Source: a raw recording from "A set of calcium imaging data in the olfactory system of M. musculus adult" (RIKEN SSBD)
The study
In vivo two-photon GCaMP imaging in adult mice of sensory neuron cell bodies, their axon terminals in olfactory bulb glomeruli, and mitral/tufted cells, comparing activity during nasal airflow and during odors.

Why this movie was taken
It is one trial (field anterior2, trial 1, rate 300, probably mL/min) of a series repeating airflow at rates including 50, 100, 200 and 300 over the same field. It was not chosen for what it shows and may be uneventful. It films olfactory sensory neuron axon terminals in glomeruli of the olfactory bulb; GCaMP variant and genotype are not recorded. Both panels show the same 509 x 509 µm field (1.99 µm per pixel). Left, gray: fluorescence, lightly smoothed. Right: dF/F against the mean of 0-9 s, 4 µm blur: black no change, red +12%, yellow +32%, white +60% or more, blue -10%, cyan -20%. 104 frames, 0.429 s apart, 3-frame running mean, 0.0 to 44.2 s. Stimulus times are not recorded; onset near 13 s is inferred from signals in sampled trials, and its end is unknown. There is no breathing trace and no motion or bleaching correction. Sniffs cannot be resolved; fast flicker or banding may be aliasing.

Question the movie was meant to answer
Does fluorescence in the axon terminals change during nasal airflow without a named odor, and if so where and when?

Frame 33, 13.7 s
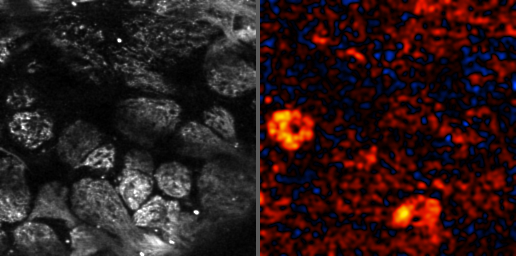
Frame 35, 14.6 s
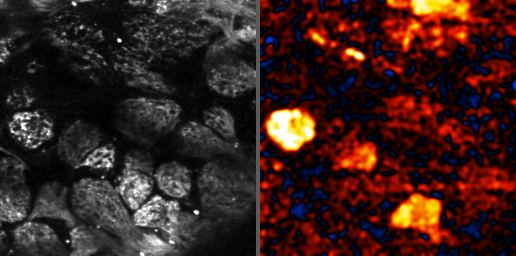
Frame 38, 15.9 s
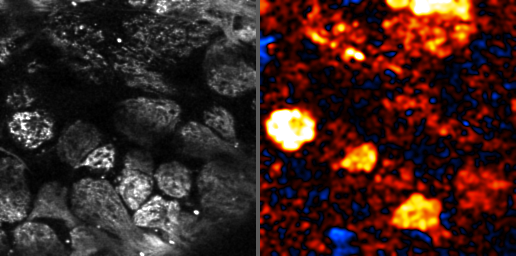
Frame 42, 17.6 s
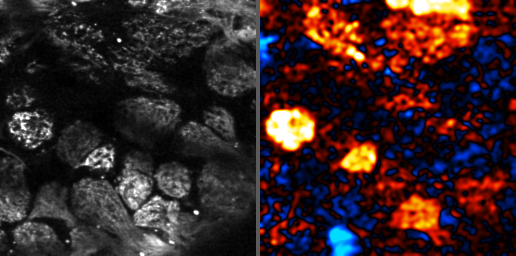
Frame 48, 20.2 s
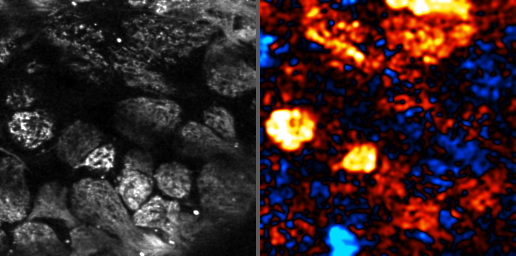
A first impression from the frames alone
One glomerulus goes from excitation, through a fade during the flow, to a depression below baseline lasting about 20 s. Frames: its terminals rise at 13.3-13.7 s, peak near 28% at 15.4-15.9 s and lose nearly all of this by 21.9 s, while the small bright glomerulus nearby is still climbing. They pass baseline near 23.5 s, reach about -15% near 27.9 s, ease to about -6% at 34.3 s, deepen again by 39.9 s and stay near -8% at the end. The opposite course next door argues against bleaching or whole-field drift. Known: presynaptic inhibition after a brief input mostly fades within about a second, so this after-effect is unusually long for a single event of that kind. Inference: long-lasting loss of excitability in these sensory neurons, renewed inhibition, or removal of a tonic stimulus could each explain it. The two-step recovery fits a single exponential poorly. According to the earlier notes, the early fade is specific to this trial and the after-depression is shallower in repeats, so trial history may matter.

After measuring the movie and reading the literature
Smell-nerve glomerulus falls from a raised resting level
After about ten seconds of airflow, one cluster of smell-nerve endings became dimmer than before, probably in large part because it had started this one trial unusually bright and fell close to the level seen after airflow in the repeat trials.

What could not be tested comes first: there is no inert label, no absolute calcium, no recording order or interval, and focus differs somewhat between movies. The cause below is therefore inference.

The terminals of this one glomerulus do what the first reader described. They brighten with airflow, fade while air still flows, and fall below their starting level: +33% at 15.4 s, +3% at 21.9 s, -20% at 27.0 s, -11% at 44 s. The dip has the outline of the glomerulus, a bright neighbour stays steady, lateral drift is under 0.15 pixel and saturation is negligible. A mask drawn from another movie gives the same dip. Temporal averaging and blur could not produce it.

Two details change. The second deepening near 40 s is shared by the field and is not there after correction; one partial recovery to about -10% remains. And 20 s is a lower limit, since recovery was incomplete at the end.

The dip recurs in 3 of 3 other rate-300 trials but is shallower each time, and is essentially absent at rate 200. The useful difference lies before the flow. In trial 1 this glomerulus starts 17-37% brighter, relative to other bright tissue, than in all 5 other movies; at most 8 of 153 other tissue blocks match that in any pair. Across rate-300 trials the level before flow ranges from 36.1 to 28.6, the level after flow only from 29.6 to 27.4. Much of the 'depression' in trial 1 thus looks like loss of a raised start. Meanwhile the excitation grows from +33% to about +90% as the dip shrinks, which argues against an inhibition scaled by the preceding response.

Evidence against my reading: without normalisation trials 2-4 start equal, and their nadirs differ from trial 1's; trial 2's excess over trial 3 is ordinary (64 of 153 blocks as large); the floor is lower at rates 200 and 50; fine-pattern correlations of 0.80-0.93 leave a focus contribution to the raised start. Partial recovery shows some true undershoot. Rate 50 fades fully without a raised start. No general rule holds elsewhere.

I infer tonic activity that airflow lowered, by clearing a ligand or by fatiguing active neurons; neither is tested. The record has no paper, and the likely source was not available. The nearest paper opened, PMC13116878, already shows glomerulus-specific, airflow-dependent basal activity; PMC9352350 states the baseline caveat. What remains new is a step-down after airflow in one glomerulus, seen with a raised start once. Interest is modest.

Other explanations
1. Response-driven after-depression (loss of excitability, presynaptic inhibition scaled by response). Against: peak grows over rate-300 trials (+33, +54, +91, +90%) while the dip shrinks. For: partial recovery, tau about 4.5 s, and dips in 4 of 4 rate-300 trials. Main cause 12%; minor added component 50%.
2. Fatigue or adaptation of an already active population (a possible mechanism of the best explanation). For: in 300_1 only 9% of the rise above baseline, 44% of the rise above nadir, remains at 22 s, against 62-67% and 68-70% in 300_2 to 300_4. Against: 50_3 fades fully without a raised start. About 25%, untested.
3. Removal of a tonic ambient or residual odorant by flow (the other possible mechanism). No odor or stimulus log. About 25%, untested.
4. Renewed inhibition in two steps. The second step goes away after common-mode correction. 5%.
5. Focus or bleaching. Within 300_1: against, because the change is glomerulus-shaped with steady neighbours and tiny drift; 5% as cause of the dip. Between movies: fine-pattern correlations of 0.80-0.93 leave it open that part of the raised start is focus; 20%.

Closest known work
Nearest opened: PMC13116878 (passages read): basal glomerular calcium in awake mice differs between glomeruli, depends on endogenous and airflow-driven sensory neuron firing and slightly on ambient odor, and permits graded decreases. Same: a resting level with room to fall. Differs: mixed cell labelling, awake, map very stable over days. Left as new: one glomerulus whose level steps down after airflow without fully returning within the recording.
PMC4585128 (passages read): 30 s odor reduces later glomerular responses for minutes, attributed to peripheral adaptation. Differs: postsynaptic cells, evoked response rather than resting level; here later responses are larger.
PMC7335155 (passages read): OSN terminals and somata in vivo, inhibitory responses more easily detected in glomeruli, GABA-B discussed as a confound. Differs: odor mixtures.
PMC9352350 (passages read): warns that baseline fluorescence may reflect expression or spontaneous activity, a caveat of dF/F; the same issue here.
Inagaki et al. 2020 (inhibition in OSNs in vivo): seen only as a reference, not opened.

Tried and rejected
Lateral motion, saturation and repeated frames do not explain the dip. Two-step recovery: not there after common-mode correction. Depth scaling with preceding excitation: opposite over rate-300 trials. A rule that any region's dip predicts its next baseline: not supported outside the target (rho 0.11, -0.18, 0.32 for successive pairs). My earlier wording of a steady decline to one constant floor over all rates: withdrawn after the reference-block test. Sharpness index: does not decide focus. 100_2 and 200_2 were not opened (five-movie limit).

